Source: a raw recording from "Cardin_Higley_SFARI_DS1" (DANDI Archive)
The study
MeCP2 regulates gene expression; its loss causes Rett syndrome and its excess MECP2 duplication syndrome. The collection was made to compare large-scale neocortical activity in awake, head-fixed control, CRISPR MeCP2 knock-down and MeCP2 overexpression mice.

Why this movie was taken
It is one excerpt of many recordings, from a knock-down animal, and was not chosen for its content. Dorsal neocortex, both hemispheres, from above; possibly rotated or mirrored. GCaMP brightens with pooled activity of many cells per pixel; the authors corrected for blood flow. Left: fluorescence, fixed contrast, gamma 0.7. Right: dF/F against each pixel's clip mean, -4.6% (black) to +5.8% (white), smoothed, with dim and noisy pixels damped. Midline and rear-vein changes are likely residual blood signal; mottling is noise. 200 frames, 0 to 59.7 s, each averaging 3 raw frames (10 Hz), about 0.3 s apart. Every 4th image line was used and enlarged; no motion or bleaching correction was added. Scale not recorded. No stimulus is listed. Wheel speed (2 s means) shows running at about 8-16 s (slowing by 18 s), 24-32 s and 42 s to the end, otherwise near rest; face movement was also measured.

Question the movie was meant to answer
How does cortical fluorescence vary over space and time in this awake animal, and does it relate to running and face movement?

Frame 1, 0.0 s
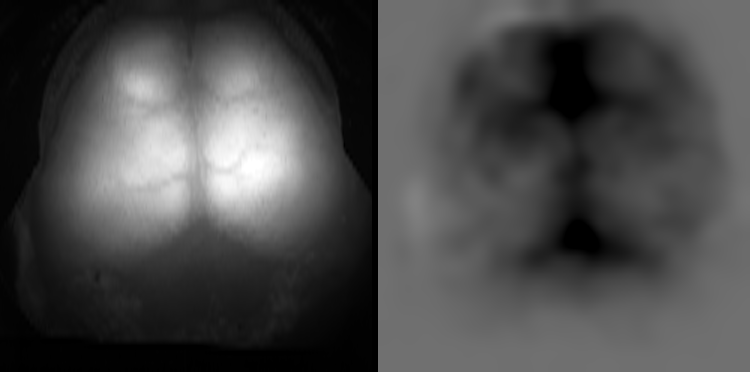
The dorsal neocortex of this awake mouse is in a low-activity state, consistent with a wheel near rest: GCaMP signal sits modestly below its clip mean over most of both hemispheres. The dip is deepest in a frontal-to-central patch of one hemisphere, probably motor or somatosensory cortex, with a weaker counterpart opposite, while posterior cortex lies nearer its mean.

Each pixel pools calcium from many cell bodies and processes. When neurons depolarise and fire, calcium enters and GCaMP brightens, so the signal follows population activity with a lag. From other work, thalamic input and long-range and callosal connections coordinate areas across hemispheres, and acetylcholine and noradrenaline shift the whole sheet with arousal, often around running and facial movement. The recording asks whether such coupling appears here, with MeCP2 knocked down; without a control animal, it cannot show what the knock-down changes.

The raw fluorescence patches, divided by surface vessels, reflect sensor expression and optics as well as activity, so they do not map active areas. The strongest drops, at the frontal midline and where the large veins meet behind cortex, are probably residual blood signal. One frame cannot separate quiet neurons from slow baseline drift.

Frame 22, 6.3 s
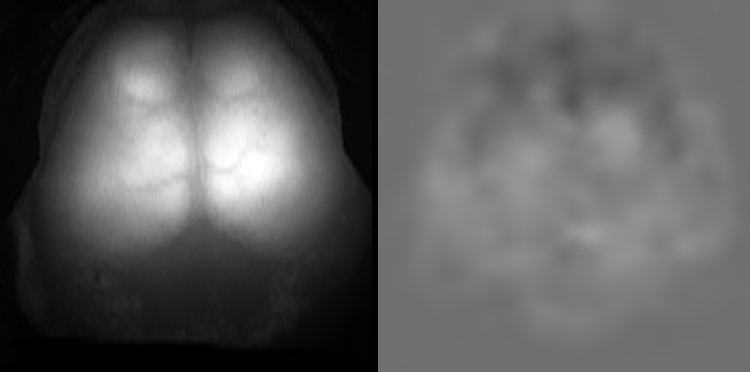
The cortex lifts out of its low state unevenly rather than by a steady climb. Both hemispheres stay below their clip mean through 3 s, easing briefly at 1.5 s, partly recover at 4.2-4.5 s, dip again at 5.1-5.7 s, then rise within about a second to slightly above the mean across central and posterior areas. Frontal cortex remains low. The clearest rise is a patch beside the midline, probably motor or limb somatosensory cortex, in the hemisphere opposite the original deepest dip; its counterpart is weaker and more diffuse.

A fast, bilateral swing like this suggests shared input, perhaps a brief arousal change while the animal is still. The wheel is at zero and the 2 s face-movement averages stay at their resting level (19-21), so neither running nor a sustained facial movement accounts for it, although a short twitch could be lost in the averaging. The midline and rear veins fade, darken and fade in step with the cortex, so part of the shared swing may be residual blood signal. Such quick reversals make slow drift an inadequate explanation on its own for the initial dip.

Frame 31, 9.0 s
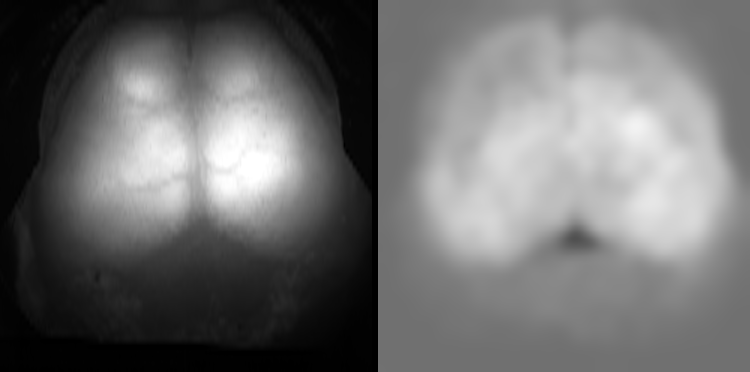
Both hemispheres switch into a broadly active state as running begins. The earlier rise peaks at 6.6 s, strongest in central and posterior cortex of one hemisphere, then fades, and by 7.8-8.1 s most cortex is slightly below its mean. GCaMP recovers at 8.4 s and by 9.0 s is about 3-4% above the mean over most of the sheet, including the previously low frontal cortex, which rises least. Posterolateral areas, probably visual and neighbouring cortex, and a central patch, probably limb somatosensory or motor, lead in amplitude; the patch is about 1% higher in one hemisphere. All regions pass half of their rise within about 0.15 s of each other, shorter than the frame interval, so no area can be said to lead in time.

In other mice, spontaneous running begins with a widespread cortical rise [PMC10120783], and cholinergic and noradrenergic axons become active before walking starts [PMC10238096]; a similar combination, with movement-related and sensory input, probably acts here. The 2 s wheel averages cannot show which came first.

The rear vein climbs with the cortex until 8.7 s, then stays just below its mean while the cortex gains a further 1.4%. The early part of the surge could therefore include residual blood signal, but the last and largest part is hard to explain that way, which favours a neural contribution.

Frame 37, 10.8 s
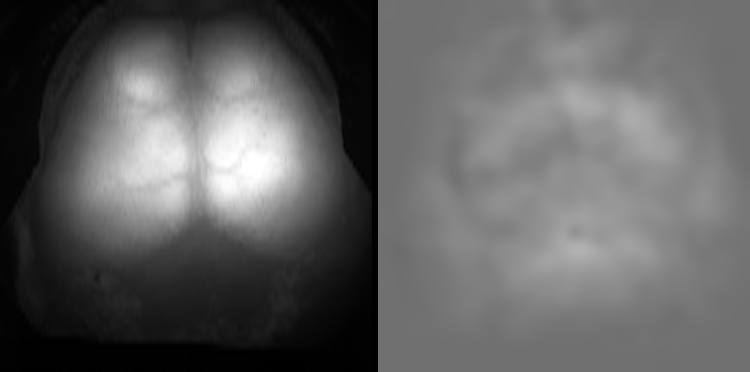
The cortex's surge at running onset proves transient: population activity peaks broadly at 9.0-9.3 s, with medial cortex filling in, then falls from 9.6 s and is near its clip mean in frontal and lateral areas by 10.8 s, although the wheel reports running faster than before. What persists is a weak arc across central cortex, probably motor or limb somatosensory, stronger in the hemisphere that held the bright central patch. Running alone therefore does not hold the whole sheet high. In other mice, noradrenergic axons fire strongly at the start of a movement bout and fall to a small fraction of their peak within 0.5-1.5 s, while cholinergic axons stay active [PMC10238096]; such a pulse, with adaptation or inhibition, probably shapes the fall, as pumps clear calcium and GCaMP unbinds it.

The rear vein reaches its mean by 9.3-9.6 s, turns bright at 9.9 s, peaks at 10.2-10.5 s and is only modestly raised at 10.8 s. It brightens sharply while cortex falls, so the cortical decline does not simply follow the vein. Other work finds that haemoglobin in the large draining veins drops early in locomotion [PMC11931294]; less absorption would brighten the vein, so it may report that venous response, imperfectly corrected.

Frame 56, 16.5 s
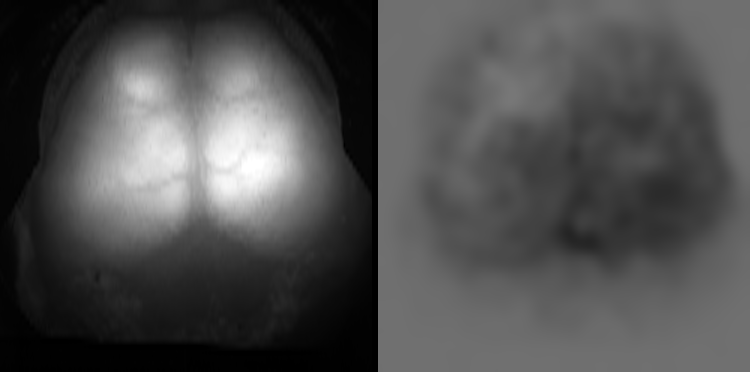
Running is accompanied by a modest, fluctuating level of cortical activity, which then collapses across both hemispheres as the run ends. A weak rebound at 11.7-12.3 s lifts most areas, then fades by 13.2 s, when a central-to-frontal arc, probably motor and limb somatosensory cortex, stays above its mean while most of posterior cortex falls below. Posterior cortex rejoins the arc at 13.8-14.4 s and slips back to about its mean at 14.7-15.0 s. Central cortex thus stays the higher of the two through the run, supporting the earlier reading of a brief onset surge followed by weaker, regional movement-related input.

Between 15.9 and 16.5 s nearly all cortex falls below its mean, deepest posterolaterally in the hemisphere whose arc was stronger at 10.8 s; a frontomedial patch opposite is spared. Loss of arousal and movement drive as the mouse stops probably lets firing drop and GCaMP unbind calcium, but the 2 s wheel averages cannot fix the order. The rear vein flips from very bright to dark in the same half-second, so residual blood signal may deepen the fall; its patchiness makes a uniform artefact less likely.

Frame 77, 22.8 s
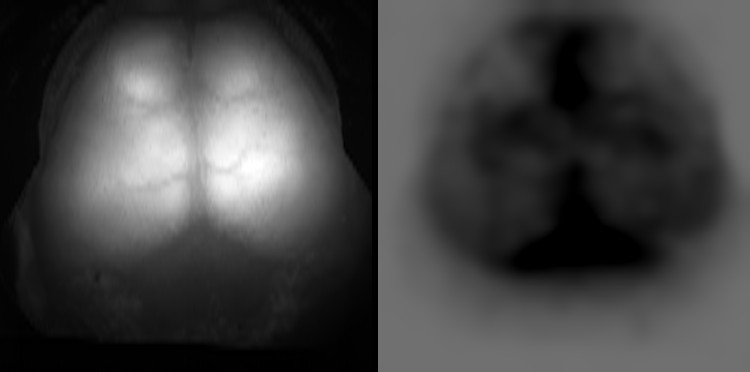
At rest, cortex recovers only in part while a pair of central patches stays quieter; then both hemispheres plunge together. Around 17.4 s the sheet regains some of its loss and then hovers about 1-2% below its mean, leaving roughly mirror-image low patches, clearest at 19.8 s, probably in limb somatosensory or motor cortex. They lie roughly where the weak running-related arc was, so reduced limb feedback and motor drive may explain them, with callosal links or shared thalamic input favouring symmetry. At 20.1 s most areas briefly rise to near their mean, and posterior cortex of one hemisphere stays raised until 20.7 s, so rest is not uniformly quiet.

Activity sags again by 21.6 s, and by 22.8 s nearly all cortex is about 3% below its mean, the lowest so far, while wheel and face averages stay at resting levels. Withdrawn excitatory drive could contribute, but the midline and rear veins darken most and spread widely, making residual blood signal a strong candidate. Body movement can shift the brain, but the brain surface stays in register during the plunge, so sideways displacement does not explain it.

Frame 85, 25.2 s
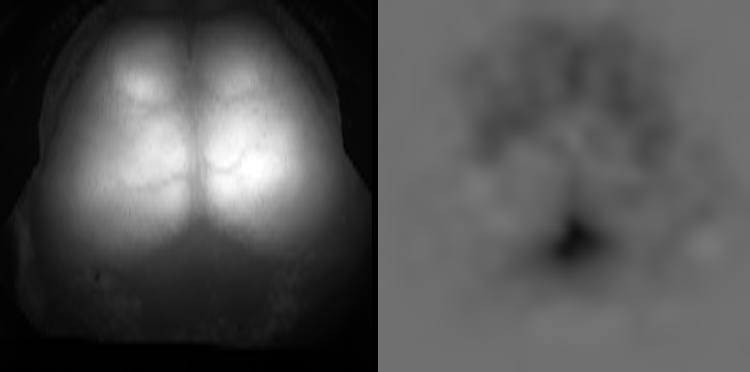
The cortex comes out of its deep low in two steps, with medial and posterior areas ahead of central and frontal ones. Both hemispheres partly recover by 23.7 s, sink again at 24.0-24.3 s, then climb close to their mean by 25.2 s. Frontal and central-lateral cortex, probably motor and somatosensory, stays lower, as frontal cortex did at 6.3 s. Posterior and medial cortex may regain excitatory drive first, perhaps from arousal or visual input, but this is a guess.

The dark zone around the rear vein shrinks, spreads and shrinks with the whole sheet, and the relapse takes about 0.3 s, so residual blood signal may carry part of the shared swings; the regional difference that outlasts them is the better candidate for neural activity. No broad surge above the mean has appeared by 25.2 s. The wheel averages only 5 cm/s over 24-26 s, against 23-32 cm/s in the first run, so steady running has probably not yet begun, and the missing surge says little about running onset.

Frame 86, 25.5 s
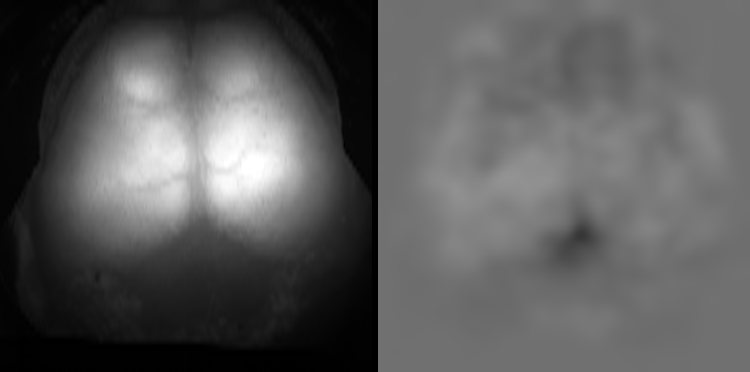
The cortex keeps climbing, probably as the mouse gets ready to run or starts to. In 0.3 s, central, posterior and lateral areas of both hemispheres move from near or below their mean to slightly above it. The rise is clearest in a medial patch of one hemisphere, probably hindlimb somatosensory or neighbouring parietal cortex, and along the opposite lateral edge. Frontal cortex also recovers but stays lower, especially beside the midline.

Arousal and movement preparation, with limb feedback and visual input if the limbs are already moving, probably add excitatory drive, raising calcium in many cells at once. The activation is still much weaker than the first run's surge. The 24-26 s wheel average of 5 cm/s fits slow stepping or a run starting near the end of that window, so this climb may precede or coincide with running rather than lag it.

The rear vein lightens in step, so residual blood signal may contribute to the shared rise. However, the vein stays well below its mean while distant lateral cortex exceeds its own, which leaves room for a neural component.

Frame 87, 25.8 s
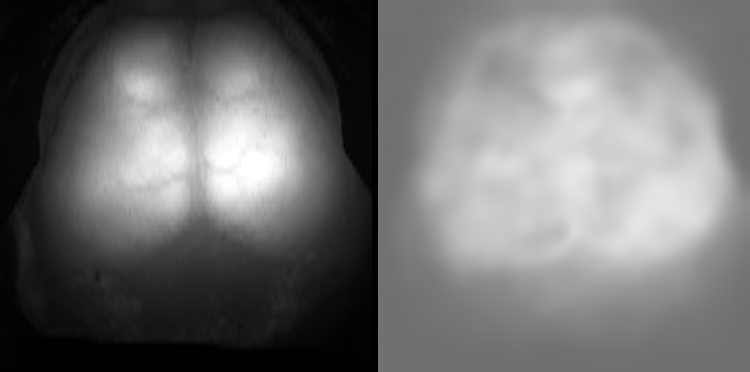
Both hemispheres surge together: within 0.3 s nearly the whole cortex jumps from near its mean to roughly 3-4% above it. This is the second broad surge of this kind, and it falls at the end of the slow 24-26 s wheel window, so it probably accompanies the true start of running. The rise is strongest in posterolateral cortex of one hemisphere, probably visual and neighbouring areas, and along the midline. Frontal cortex joins at about 2%, its lateral parts lowest, so the regional order has largely dissolved.

A synchronous burst of excitatory input at movement onset, perhaps from arousal, could drive many neurons at once, and GCaMP can rise this fast.

However, the rear vein and frontal midline flip from dark to bright in the same step, unlike at 9.0 s, when the vein held just below its mean. This weakens the vein-based argument I made at 25.5 s: residual blood signal may add to the shared jump, while the posterolateral excess is the better candidate for neural activity. The brain surface does not shift sideways here, so such movement is an unlikely cause.

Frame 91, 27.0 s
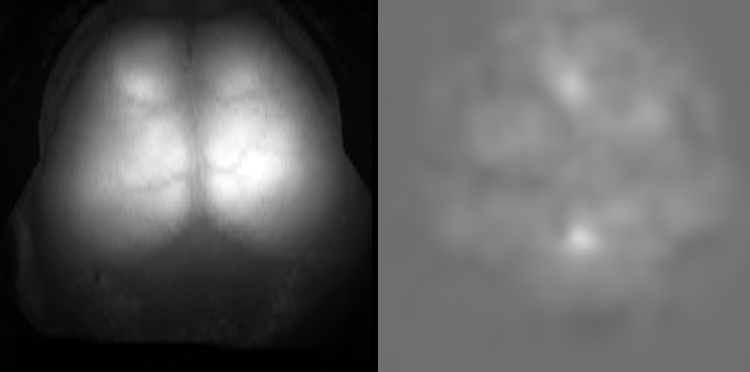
The second run's surge peaks and collapses within about a second, so again the onset drive is transient. At 26.1 s posterolateral cortex of one hemisphere, probably visual and neighbouring areas, exceeds the +5.8% display limit, so its true peak is unknown; frontolateral cortex in both hemispheres rises least. The posterior excess persists at 26.4 s, but by 27.0 s most cortex is barely above its mean, although the wheel still reports running. Weak central patches remain in both hemispheres, perhaps motor or limb somatosensory, echoing the residue after the first surge.

A brief arousal or visual-input pulse, then inhibition or adaptation, could explain this, with calcium clearance and GCaMP unbinding shaping the fall.

As cortex fades, the rear vein and frontal midline stay bright, standing out most at 26.7 s. This recalls the vein brightening after the first surge and suggests lingering blood signal. Their separation from the cortical fall modestly supports a neural part, though blood volume or brain movement may still have inflated the peak.

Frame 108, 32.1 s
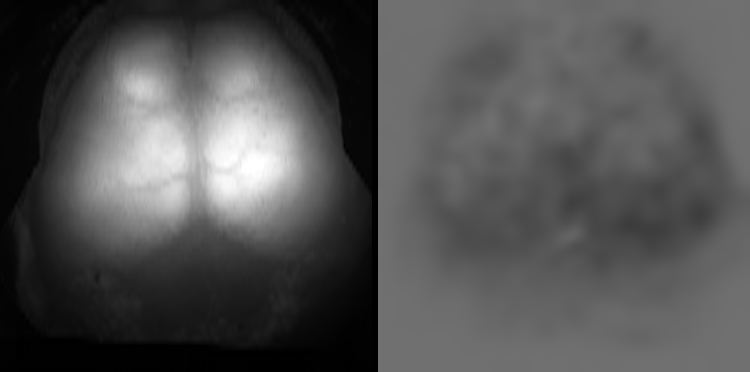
During the later part of the run, both hemispheres keep a weak central-to-frontal activity while posterior cortex falls away, and as the run ends nearly the whole sheet drops. Paired central patches, probably limb somatosensory or motor cortex, stand about 2% above their mean at 27.9-28.8 s. By 30.3 s they remain near theirs while posterolateral cortex, probably visual and neighbouring areas, has sunk below. This repeats the regional split of the first run. In other mice, running depolarises limb motor cortex steadily but primary visual cortex only at first, with hyperpolarisation after [PMC5883328], which fits sustained motor drive and limb feedback to central areas once the onset pulse wanes. The rear vein is only faintly bright at 30.3 s, so it does not readily explain this symmetrical pattern.

A nearly uniform rise at 30.6-31.2 s comes as the average wheel speed picks up from 18 to 27 cm/s, so renewed drive is possible; but the rear vein exceeds the display limit and the midline brightens with it, which makes the rise less secure as neural activity. By 32.1 s the vein is slightly below its mean and cortex is low, deepest posteriorly. Falling arousal as the mouse stops could contribute, as at 16.5 s, but residual blood signal may exaggerate the swing.

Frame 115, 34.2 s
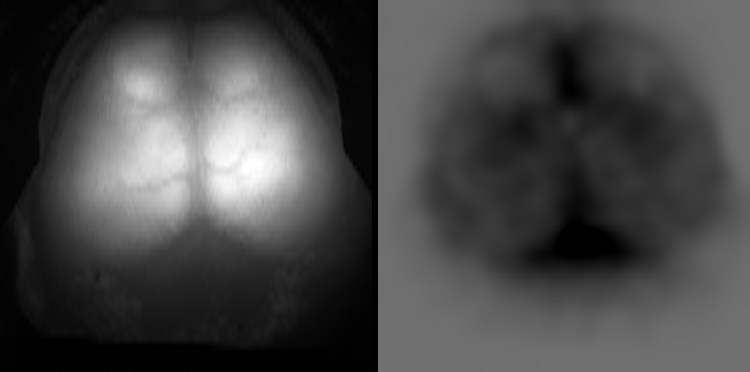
At rest after the run, the cortical deficit moves from posterior to central areas, then both hemispheres sink together. Through 32.7 s posterior cortex is lowest, and at 33.0-33.3 s most of the sheet partly recovers. By 33.6 s low central patches emerge in both hemispheres, while a medial strip in one hemisphere is spared. These patches, probably limb somatosensory or motor cortex, resemble the pair at 19.8 s, supporting the idea that central areas lose limb feedback and motor drive after running, somewhat later than posterior cortex quiets.

The deep fall at 33.9-34.2 s is harder to read as neural. The rear vein darkens from 32.4 s, then spreads below the display limit along with the frontal midline, so residual blood signal probably deepens it; the central patches remaining darker than frontolateral cortex are better evidence of reduced firing. This plunge follows a run, whereas the one at 22.8 s came before running, so such lows seem to belong to rest itself rather than to preparation for movement.

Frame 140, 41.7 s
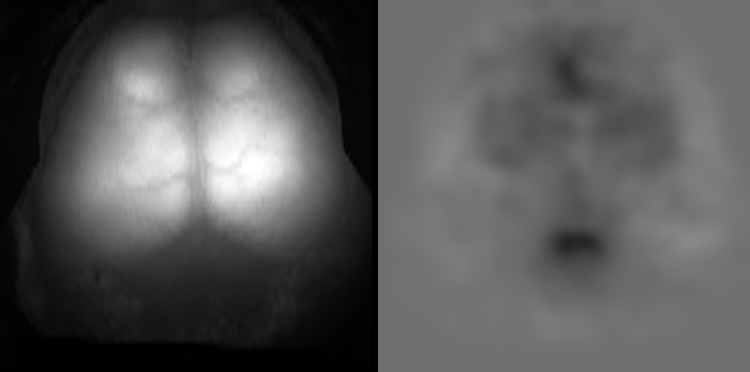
Both hemispheres stay in a resting low state for several seconds, mostly with central cortex quieter than its surroundings, then most areas recover just before the next reported run. Paired central patches, probably limb somatosensory or motor cortex, remain the clearest low areas from 35.4 to 39.3 s, about 1.4% below frontal cortex. By 40.2-41.1 s they have largely merged into a more even low, and at 41.7 s they reappear weakly while lateral and posterior areas have reached or just exceeded their means.

The long central low supports the idea that these neurons fire less without limb feedback and motor drive, but its fading while the mouse is still at rest shows that stillness alone does not fix it. The mouse runs for over half the clip, so the mean is weighted toward running, and these areas appear low at rest.

The rear vein and cortex partly separate: at 37.8 s the vein's dark zone almost vanishes but the patches remain, and at 40.5 s the zone is wide again while the patches have faded. Blood volume therefore does not readily explain the central pattern. The late recovery could reflect rising arousal before running, and average face movement does rise from 11 to 20, but the vein fades with it.

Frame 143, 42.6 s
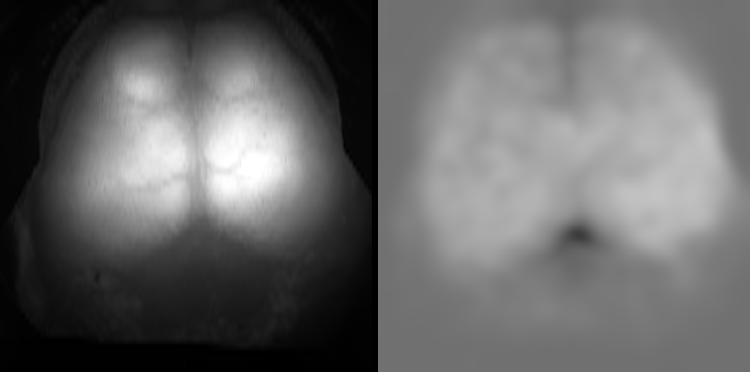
Both hemispheres switch from rest to broad activation as the third run begins, so all three reported runs are now accompanied by a cortex-wide surge. Lateral, posterior, medial and much of frontal cortex rise above their means at 42.0 s while the paired central patches, probably limb somatosensory or motor cortex, and the frontal midline stay low. The patches follow at 42.3 s, and by 42.6 s nearly all the sheet is roughly 2-3% above its mean, highest posterolaterally and laterally in one hemisphere.

Lateral cortex reaches half of its rise first, near 42.0-42.1 s, and the central patches about 0.3-0.4 s later. Arousal, whisker or visual input may excite the surrounding areas first, with limb feedback and motor drive recruiting central ones as stepping starts, though 2 s wheel averages cannot time movement against this sequence, and one onset cannot establish it.

The rear vein stays dark throughout and darkens further at 42.3 s as cortex brightens. This favours a neural contribution more than the 25.8 s jump did, without excluding residual haemodynamics.

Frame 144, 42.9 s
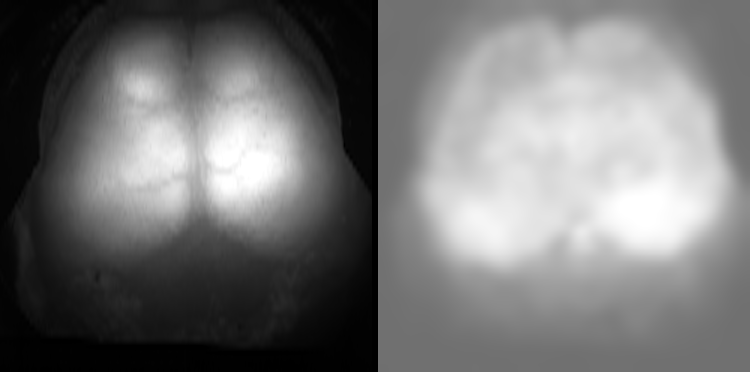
The third run's surge nearly doubles within 0.3 s, and posterior cortex now pulls clearly ahead. Most of both hemispheres climbs from about 2-3% to 4-5% above its mean. Posterolateral cortex, probably visual and neighbouring areas, reaches the display limit in the hemisphere that already led, so its true peak is unknown, and rises slightly less in the other. Frontal and far-lateral cortex also gains, but least.

An arousal-linked increase in drive, together with visual input as the mouse starts to run, probably excites many posterior neurons at once; in other mice, primary visual cortex depolarises at the start of a run and then hyperpolarises [PMC5883328]. The near-mirror posterior excess fits shared thalamic or neuromodulatory drive.

The rear vein flips from dark to bright in this step, and the frontal midline fills in, as at 25.8 s. The dark-vein argument from 42.6 s therefore supports only the first part of the surge: residual blood signal may inflate this shared jump, while the posterior excess remains better evidence of neural activity.

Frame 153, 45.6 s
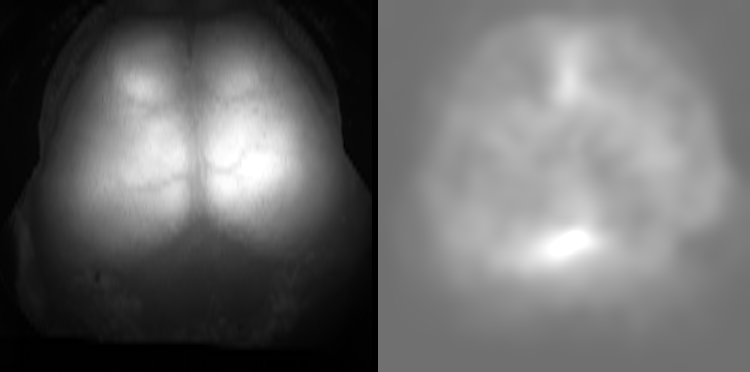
The third run's surge is again transient, but the cortex settles to a modestly active state instead of returning to rest. From 43.2 to 43.5 s most of both hemispheres is still about 3.5% above its mean, with the posterolateral excess, probably visual cortex, persisting in the leading hemisphere. By 43.8 s that excess has largely gone, and from 44.1 s cortex stays roughly 2% above its mean while the mouse runs. Weak paired central patches, probably limb somatosensory or motor cortex, stand out at 44.4-45.0 s, as after the earlier surges, but blur into a broader patchy level by 45.6 s. Adaptation or inhibition, and a waning noradrenergic onset pulse, probably end the burst, leaving cholinergic arousal and limb feedback to sustain weaker firing.

The rear vein dims to about 2% above its mean at 43.2 s, below the neighbouring cortex, while cortex falls by only about 0.5%, so cortex does not simply copy the vein. The vein then exceeds the display limit as cortex falls, recalling the brightening after the first two surges; an early loss of blood from the draining veins at the start of running, imperfectly corrected, is plausible.

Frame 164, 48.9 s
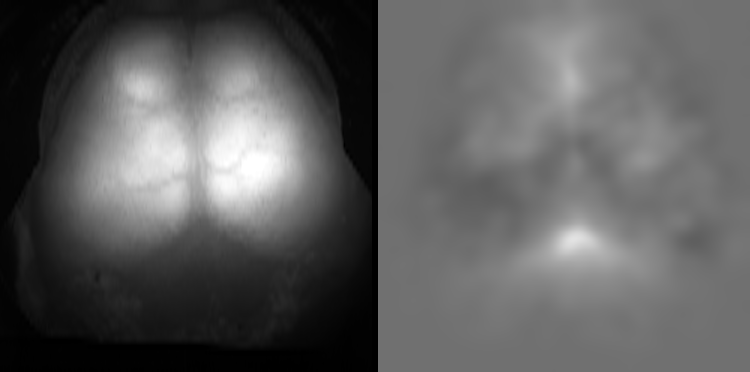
As the third run continues, activity withdraws from posterior cortex while a central-to-frontal arc holds on and then weakens. Posterior cortex of one hemisphere is already slipping at 46.2-46.5 s, and both sides recover briefly at 46.8-47.1 s. By 47.4 s the arc, probably motor and limb somatosensory cortex, stands about 2-3% above its mean in both hemispheres, and at 47.7 s it persists while posterior cortex has sunk to within about 1% of its own. By 48.9 s only weak paired central patches remain slightly raised, and posterolateral cortex is low, most clearly in one hemisphere.

All three runs now show this regional split, supporting limb feedback and motor drive to central neurons after arousal or visual drive to posterior areas wanes. The level I described as settled at 45.6 s was only temporary, since most cortex returns to near its mean while the wheel still reports running, though its average falls from 25 to 18 cm/s in the 48-50 s window.

The rear vein dims sharply at 47.7 s and rebounds at 48.0 s, yet the arc keeps weakening through the rebound, so residual blood signal does not readily explain it.

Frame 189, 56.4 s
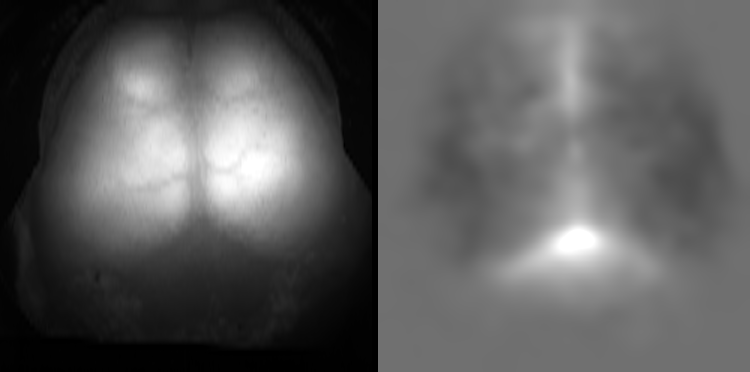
While the wheel still reports running, both hemispheres dip, surge twice and then sink again, so locomotion does not set one fixed cortical level. Most cortex is mildly low at 49.5-50.1 s, when the mouse is running slowest of this bout so far (18 cm/s over 48-50 s), rises almost uniformly to roughly 2% above its mean at 50.7-51.6 s as the average recovers to 23 cm/s, and subsides by 52.5 s. A second, similar rise peaks at 53.1-53.4 s, within the window of highest face movement so far. Changes in pace, arousal or facial movement could each trigger such mid-run surges, so they are not confined to running onset.

At 53.7-54.0 s the central-to-frontal arc, probably motor and limb somatosensory cortex, stands out again while posterior areas are lower, suggesting movement-related input. The arc weakens by 55.2 s, and by 56.4 s most cortex is below its mean, deepest laterally on both sides. Average face movement stays high, so a loss of facial input is not the obvious reason; in other mice, running hyperpolarises barrel cortex [PMC5883328], which could fit.

The rear vein is still near or below its mean while cortex surges at 50.7 s, and exceeds the display limit as cortex sinks at 56.4 s. That opposition argues against one shared brightness change, though imperfect blood correction could still deepen the cortical fall.

